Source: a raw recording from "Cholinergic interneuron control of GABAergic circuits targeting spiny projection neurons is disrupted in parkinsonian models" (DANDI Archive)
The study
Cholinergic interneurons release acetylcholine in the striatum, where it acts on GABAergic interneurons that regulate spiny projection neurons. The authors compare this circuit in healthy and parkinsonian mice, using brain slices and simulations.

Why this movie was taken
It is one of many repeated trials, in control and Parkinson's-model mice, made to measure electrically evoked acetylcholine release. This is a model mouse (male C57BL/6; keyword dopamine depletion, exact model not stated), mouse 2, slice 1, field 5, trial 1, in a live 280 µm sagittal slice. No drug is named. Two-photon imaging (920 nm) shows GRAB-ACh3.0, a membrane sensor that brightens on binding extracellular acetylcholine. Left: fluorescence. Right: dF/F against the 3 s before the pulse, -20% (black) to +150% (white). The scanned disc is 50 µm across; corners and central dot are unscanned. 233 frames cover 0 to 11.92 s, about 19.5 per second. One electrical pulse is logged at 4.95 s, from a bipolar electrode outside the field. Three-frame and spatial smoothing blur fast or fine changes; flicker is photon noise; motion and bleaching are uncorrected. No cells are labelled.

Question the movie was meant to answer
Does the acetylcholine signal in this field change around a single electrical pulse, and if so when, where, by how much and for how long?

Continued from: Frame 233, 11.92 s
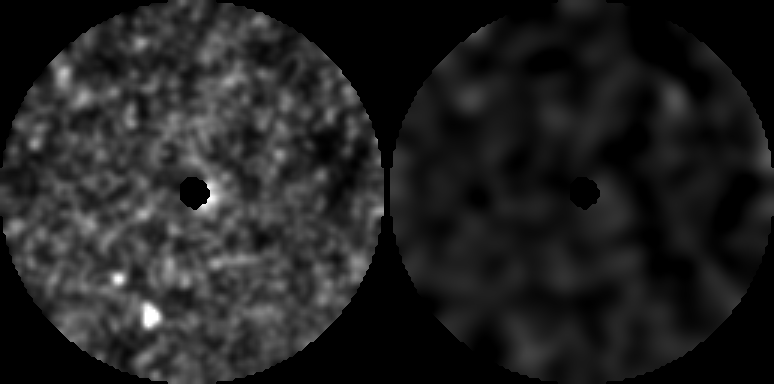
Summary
Striatal cholinergic axons release acetylcholine into the neuropil, where acetylcholinesterase and diffusion remove it; GRAB-ACh3.0 reports what reaches sensor-bearing membranes. Before the pulse the tissue showed no transients, only photon noise on a slow decline from about 8% to -1% dF/F that is probably early bleaching. The frame starting at 4.93 s, which contains the logged pulse, brightened to about 18% on average, centre before margin. The signal reached 44% at 4.98 s and peaked at 56% at 5.04 s. The pulse probably recruited many axons together, directly or through other fibres. The centre-first order recurs in control and other model recordings, so it probably comes from the scan and not from a spreading front. Clearance then overtook arrival: the signal fell to 35% by 5.24 s, 24% by 5.34 s and 9% by 5.60 s. It was near rest by 5.86 s and fully back by about 6.1 s. No second release followed. From about 7 s the signal settled 4-5% below baseline and stayed there, probably through bleaching or a small focus shift.

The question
Yes: acetylcholine signal rises around the pulse, and this movie answers clearly for its one field and trial. The rise appears in the frame containing the pulse, peaks about 0.1 s later at a field average of 56% dF/F (about 40-70% over most neuropil, near 100% in the strongest patches), halves in another 0.27 s and is nearly gone within 0.9-1.2 s. It spans the field but is weak in sensor-poor gaps. The 4.88, 4.93, 4.98, 5.04, 5.34 and 5.86 s frames show it best. Exact onset, true peak and fine release sites are only partly answered, because of scan timing, smoothing, noise and sensor kinetics. Any effect of the Parkinson's model is not answered by this trial; a few other fields, control and model, varied widely in peak (about 20-100%) and half-decay (about 0.16-0.48 s), so group averages are needed.

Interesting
1. The response was uneven, and its pattern at the peak persisted into the decay, in frames that share no data. Patches such as those at the upper left of centre and below the right-hand gap could mark denser release sites or more working sensor. I am fairly confident that the pattern is real, not of its cause. Repeated pulses in the same field, a saturating acetylcholine map and a label for cholinergic axons would separate them. The apparent centre-to-margin spread should not be read this way; faster line scans, tetrodotoxin and receptor blockers would test conducted, direct and relayed release.

2. No dip or rebound that recovered followed the response, but the signal stayed 4-5% low from about 7 s. A synchronous pause in interneuron firing is unlikely to last to the end of the recording, and an unresponsive bright spot dimmed as well, so bleaching or focus is the better guess. Confidence is moderate, because a lasting fall in tonic acetylcholine would look similar and the decaying tail could hide a small early pause. Unstimulated controls, a muscarinic antagonist to reveal the sensor's floor, and cell-attached recordings would test this.

3. Gaps at the right, left and upper left kept their places and responded weakly. They are probably cell bodies, fibre bundles or vessels with little sensor, not acetylcholine-free zones. The brightest spots did not respond either and are probably autofluorescent or otherwise unresponsive material. I am fairly sure of the weak responses, but not of identity. Structural dyes or cell markers, plus saturating acetylcholine, would test this.

